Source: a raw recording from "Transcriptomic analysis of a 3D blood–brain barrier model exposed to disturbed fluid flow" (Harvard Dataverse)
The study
The authors build a bifurcating channel lined with human brain endothelial cells (hCMEC/D3), surrounded by smooth muscle cells and astrocytes in collagen-based hydrogel (lumen radius 472 µm). They ask how disturbed and fully developed flow affect endothelial gene expression and barrier function, and test the role of lumican, a proteoglycan.

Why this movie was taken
It is one of a set of permeability time-lapses, one per stage position. From the file name, endothelial lumican was knocked down by siRNA and 10 µg/mL lumican was added to the surrounding gel. After 24 h of flow, the live vessel is perfused with 4 kDa FITC-dextran at 10 µL/min (assay inferred). Grey is widefield dextran fluorescence; cells are unlabelled. 20 frames, 30.7 s apart, 0 to about 583 s; 4.88 µm per pixel, field 3.3 mm wide. Time from start of dye perfusion to first frame, flow region and flow direction are unknown. Binned 3x3, fixed contrast, gamma 0.8; brightness cannot be compared between movies. Probably already registered: field rotation, sliding and black borders are processing artefacts. No optical sectioning; no matching control movie is identified.

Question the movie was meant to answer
How does tracer fluorescence inside and outside the lumen behave over about 10 min, as a measure of barrier permeability?

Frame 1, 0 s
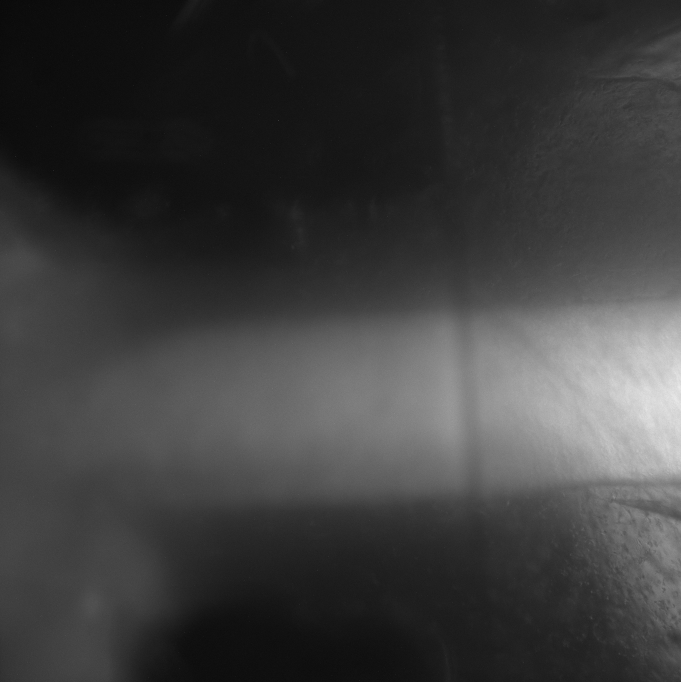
This engineered vessel models the blood-brain barrier: a monolayer of human brain endothelial cells lines a channel in collagen-based gel, with smooth muscle cells and astrocytes around it. Normally, tight junctions between endothelial cells restrict paracellular passage, and the supporting cells and matrix help maintain them. A 4 kDa dextran is small enough to report modest junctional leakiness; once across, it should spread through the gel by diffusion. Here the endothelium has reduced lumican, a matrix proteoglycan, while the gel contains added lumican, so the assay probes whether lumican supplied from outside accompanies a tight or leaky barrier.

The lumen already carries tracer, forming a bright band about 0.9 mm across, close to the expected 944 µm diameter. Much of the flanking gel is far darker, so dextran is not evenly distributed between vessel and matrix. However, the signal is strongest at one end of the vessel and fades toward the other, where it merges with a broad, dim glow that may be a branch region, tracer outside the lumen or out-of-focus light. Gel beside the bright end also glows, possibly from earlier leakage or scattered lumen light. Without optical sectioning, this single frame cannot establish permeability; the change over time outside the wall matters.

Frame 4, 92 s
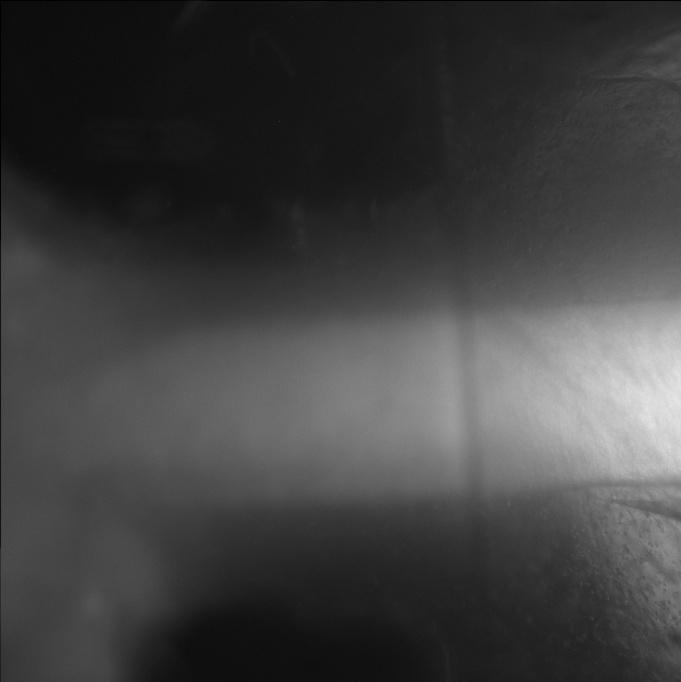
Dextran is crossing the endothelium and accumulating in the adjoining gel. Over these 92 s the matrix within 100 µm of the wall brightens by about 20% on both sides of the mid-vessel stretch, while the lumen gains only about 4%, so the wall stands out less. The distant dark region beyond the glowing gel barely changes.

That pattern fits tracer passing the endothelial layer, probably between cells, and then diffusing outward. In water a 4 kDa dextran diffuses at about 1.5 × 10⁻⁶ cm²/s [PMC3821608], so it should spread at most about 150 µm in this time. The gel brightens by a similar fraction as far as 300-400 µm out, so the outer part of the gain probably comes from dextran that left the lumen before recording began. The gain is gradual, runs along both walls and has no discrete plume, which argues against a large tear here, though many small junctional gaps would look the same.

The dim glow at the vessel's faint end also rises by about 7%, so out-of-focus light or continued filling there could contribute a little. Without a control, this change cannot be assigned to lumican loss or to the added lumican.

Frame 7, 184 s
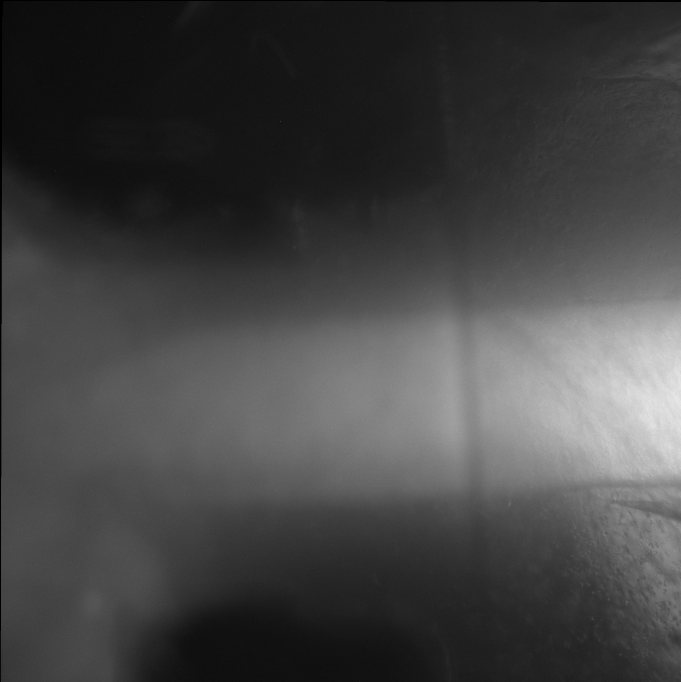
Dextran keeps crossing the endothelium into the gel at nearly the same pace, without a new route opening. Between 92 and 184 s the matrix beside the mid-vessel wall gains about another 15% on both sides, and gel 300-400 µm away gains almost 20%, so tracer is spreading outward as well as collecting at the wall. No plume or focal leak appears, and the distant region stays dark.

The mid-vessel lumen rises by only about 3%. Its supply is therefore not failing, and leakage is unlikely to deplete it: at 10 µL/min through a channel this wide, steady flow would replace the dye across the field in roughly 15 s. Part of the small rise over the lumen may itself be leaked dextran, because a widefield view also collects light from gel above and below the channel.

A focus drift could imitate leakage by spreading lumen light outward, but it should also make the lumen dimmer, and the fine gel texture near the bright end keeps its strength. Dextran accumulation outside the endothelium is the better explanation.

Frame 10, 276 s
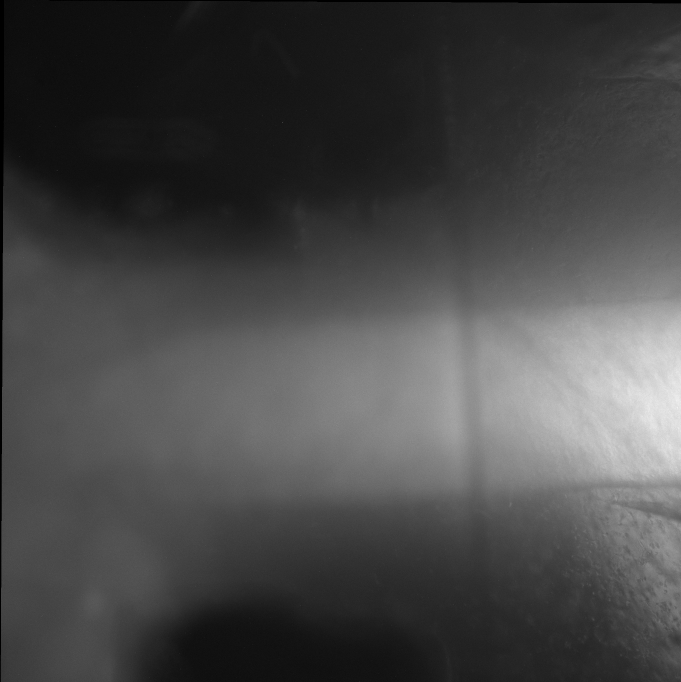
The endothelium stays in the same leaky state and shows no sign of tightening or opening further. From 184 to 276 s the gel bordering the mid-vessel gains about 13% on both sides, nearly the same absolute step as in the previous 92 s, while gel 300-400 µm out gains almost 20%. The distant region stays dark and no plume forms.

A nearly constant gain is expected if the endothelial layer limits how fast dextran enters the gel, because the lumen still holds much more tracer than the matrix. The lumen rises by only about 3%, so the concentration driving leakage is nearly steady. Outward diffusion then flattens the gradient, which explains why the more distant gel gains proportionally more than the gel at the wall.

The wall outline and the fine oblique texture over the bright lumen, possibly endothelium or matrix, hold their positions, so nothing suggests wall retraction or detachment at this resolution. Scattered lumen light may add some of the signal, but a 3% brighter lumen is too small a change to produce this rise.

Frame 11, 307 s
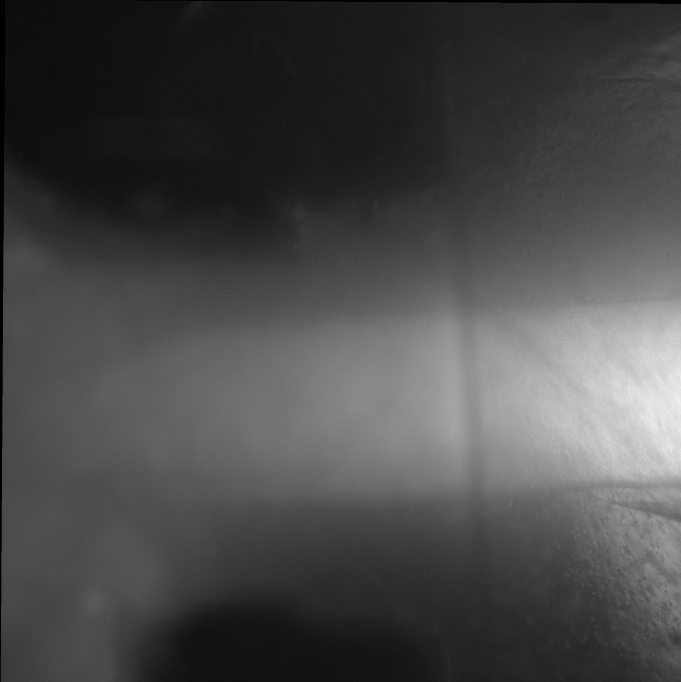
Dextran continues to enter the gel at the established pace over these 31 s, and no new leak opens. The gel along both mid-vessel walls gains about 4% and gel 300-400 µm out about 6%, each close to one third of its gain in the previous 92 s. The step is small enough to miss by eye but lies on the same steady trend, so the endothelium has neither sealed nor failed.

For a 4 kDa dextran that has already been spreading for at least 5 min, diffusion should advance the front only about 10-15 µm in this interval. The gain therefore appears mainly as brighter gel within the existing gradient, not as a visibly moving edge, and the wall holds its position.

The lumen, from its bright end to its faint end, rises by only about 1%. Dye supply thus remains nearly steady and cannot account for the larger fractional gain outside the wall.

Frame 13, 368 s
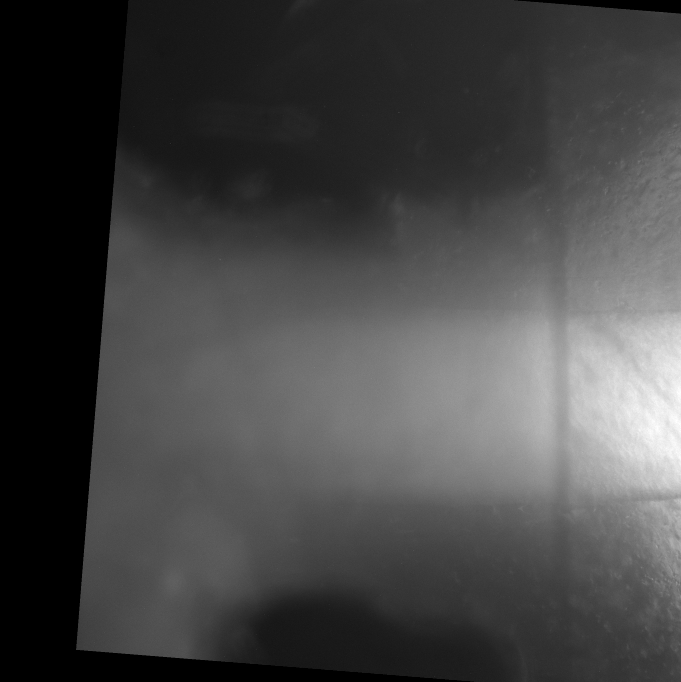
Most of the abrupt brightening in this interval is not new leakage, although the slower leak continues beneath it. From 307 to 338 s the gel beside the mid-vessel already gains about 8%, twice its usual step, and by 368 s it gains about another 14%. The distant dark region brightens by about half in that last step. Dextran of 4 kDa would diffuse only some 60-100 µm in 31 s, so it cannot have crossed the endothelium and reached places roughly a millimetre away.

The gel's granular texture and part of the wall outline also sharpen together, and other stretches of the same device shift in the same interval. A change in the device's position or focus is therefore more likely than an event in this endothelium. The mid-vessel lumen brightens by only about 6% in the last step, and no plume leads from the wall.

Once the distant haze is subtracted, the gel next to one wall rises from about 0.57 to 0.62 of the lumen signal, close to its earlier pace. Endothelial leakage has thus probably continued without a jump. The wall shows no rupture where it remains in view; most of the sideways slide comes from processing and hides part of the bright end.

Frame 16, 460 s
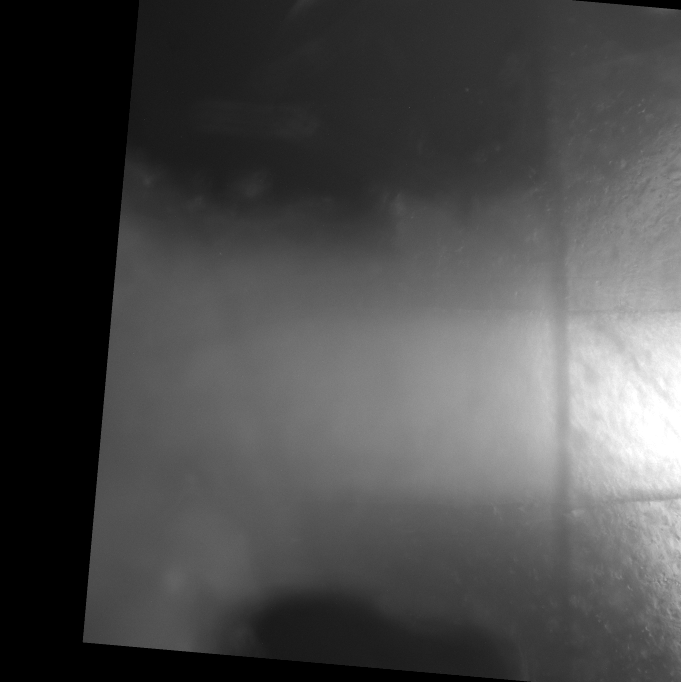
Dextran keeps collecting outside the endothelium, and no new route opens in these 92 s. Gel within 100 µm of the mid-vessel walls gains about 13-14%, and gel 300-400 µm out almost 20%, while the mid-vessel lumen gains about 5% and the faint end 3%. No plume leaves the wall, and the wall holds its position. A steady gain that spreads outward fits continued leakage and diffusion better than the abrupt rise before it did.

The distant dark region also rises by about 20%, and the brightest part of the lumen by about 12%, so extra collected light contributes here. With distant haze subtracted, the gel next to one wall still climbs from about 0.62 to 0.67 of the lumen signal. The endothelium is therefore probably still leaking substantially, even though the raw gain exaggerates it.

A straight dark line crosses lumen and gel alike, and both are brighter beyond it. Similar lines cross other stretches of this device, so it is probably a device edge, and part of the "bright end" reflects optics, not a leakier endothelium. The mid-vessel stretch is the safer place to judge permeability.

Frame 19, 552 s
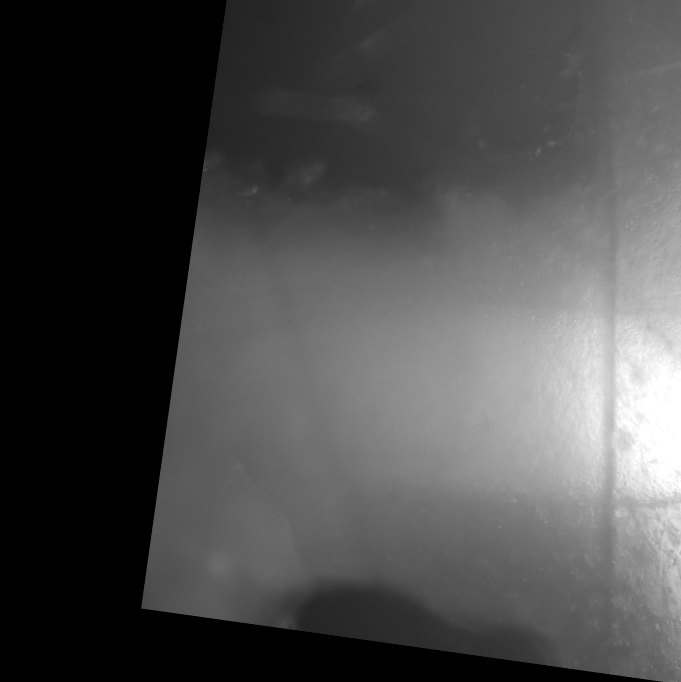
Dextran continues to accumulate beside the vessel, with an optical jump at the end of the interval. From 460 to 522 s the gel along the mid-vessel walls gains about 9-11%, and gel 300-400 µm out about 14%, against about 4% for the lumen, so the endothelium is still letting tracer through.

The sharper rise at 552 s is probably not a sudden barrier failure. Within one 31 s interval the near gel gains about 15-17%, but the distant dark region gains about 35-40%, far beyond the 60-100 µm that dextran could diffuse, and no plume leads out from the wall. Specks in the distant region, possibly cells or debris, sharpen while the wall lines near the bright end blur, so a different depth is probably in focus. Fine texture and dark patches that stand out more over the bright lumen may be endothelium or matrix at that depth, not newly detached cells.

This repeats the 368 s step, and other stretches of the same device shift at about the same time, which strengthens the mechanical or optical explanation. The gains between the jumps remain the better evidence for leakage; adding the jumps would overstate permeability.

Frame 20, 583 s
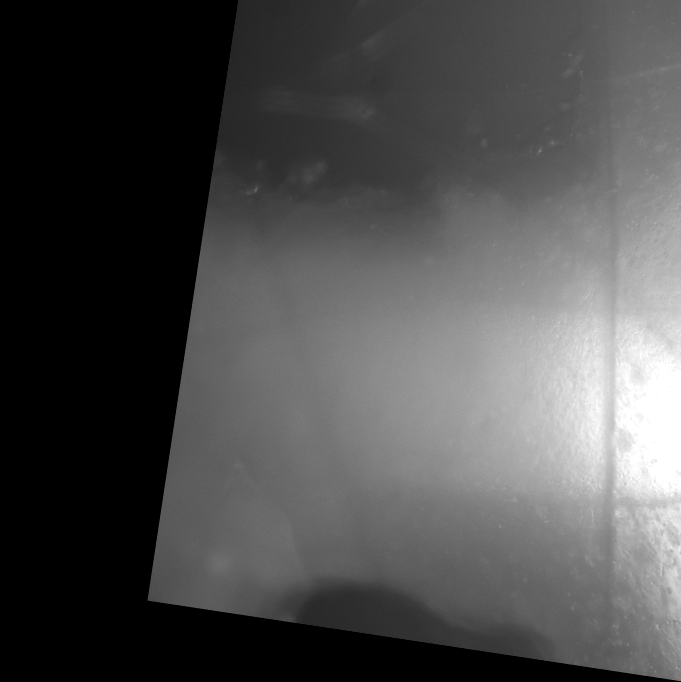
Dextran is still accumulating outside the endothelium at the end, and no focal leak has opened. In this last 31 s the gel beside the mid-vessel gains about 5-7%, the lumen about 3-4% and the faint end about 1%, while the walls hold their position. The distant dark region rises by about 6-11%, so part of this step is collected light, not passage between endothelial cells. The brightness gained at 552 s persists, but persistence alone does not make it leakage.

The glowing gel ends at an uneven, lobed border roughly 500-600 µm outside the mid-vessel walls, and this border has not moved. Dextran diffusing for 10 min could reach a similar distance, but should leave a smooth gradient, so the border probably marks the edge of the gel or a device boundary rather than the tracer front.

Over the whole movie, sustained and substantial leakage through a distributed route, without rupture, is the best reading. After subtracting distant haze, gel next to the two walls rises from about 0.34 and 0.25 to 0.75 and 0.55 of the lumen signal, although the optical jumps inflate the later values. Whether added lumican helped knockdown cells keep their barrier cannot be judged without matched controls.

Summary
In this model, brain endothelial cells line a channel in cell-laden gel, and their junctions should slow the passage of 4 kDa dextran. At 0 s the lumen carries dextran and the gel beside the mid-vessel is much darker, although some gel already glows.

From 0 to 307 s gel within 100 µm of the mid-vessel walls brightens steadily by about 60-65%, and gel 300-400 µm out by almost 80%, while the lumen gains only about 12%. The gain runs as a band along both walls and is larger there than over the lumen itself. Dextran therefore almost certainly crosses the endothelium and spreads outward by diffusion, perhaps helped by fluid seepage. The pace does not slow, as expected if the endothelial layer limits entry from a well-supplied lumen. No plume or rupture appears, which favours a distributed route, such as many junctional gaps.

Brightness jumps at 368 and 552 s reach places diffusion could not reach in 31 s. Other stretches of the same device shift at about the same times, so device position or focus probably changed. Between the jumps the gel keeps gaining faster, in proportion, than the lumen. By 583 s gel next to the mid-vessel has about 70-80% of the lumen's signal, partly for optical reasons.

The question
The movie answers this partly. At mid-vessel the lumen rises only about 12% through 307 s, while the adjoining gel rises by more than half. With distant haze subtracted, the gel next to the two walls goes from about 0.34 and 0.25 to 0.57 and 0.41 of the lumen signal. A brighter lumen cannot explain this. Focus drift is also unlikely, because fine gel detail keeps its strength until the first jump.

With the usual vessel formula, P = (1/ΔI)(dI/dt)(r/2) [PMC11941619], this stretch would give roughly 2 × 10⁻⁵ cm/s. That is an order of magnitude only: widefield haze, tracer present before 0 s and the gel's outer edge all bias it. Frames from 338 s onward mix continuing leakage with optical changes and should not set a value. Knockdown vessels without added lumican also brighten outside their walls, but region, exposure and dye timing differ. The movie therefore cannot show whether lumican loss or added lumican altered the barrier.

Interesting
1. The glowing gel meets a lobed border, roughly 500-600 µm outside the mid-vessel walls. Gel inside it brightens strongly, the region beyond hardly at all by 307 s, and the border sharpens without advancing. Dextran is probably filling the gel up to a material edge. I am fairly confident of an edge, but not of what forms it. Brightfield imaging and labelled collagen would test this; changing lumen pressure would reveal fluid-driven transport.

2. The leak is nearly even along the vessel. By 307 s the gain beside each wall varies little along mid-vessel and falls toward the faint end, so the low wall contrast there does not mark a leakier endothelium. One wall gains somewhat more than the other, perhaps from gel thickness or junctions; confidence is low. Confocal dextran imaging, then VE-cadherin and ZO-1 staining along the same vessel, would separate these.

3. Fine oblique texture overlies the bright lumen at 0-307 s. It could be endothelial alignment or matrix fibres, possibly affected by lumican, which keeps collagen fibrils ordered in cornea [PMC3914189]. Confidence is low. Actin and junction staining with second-harmonic collagen imaging, with and without lumican, would identify it.

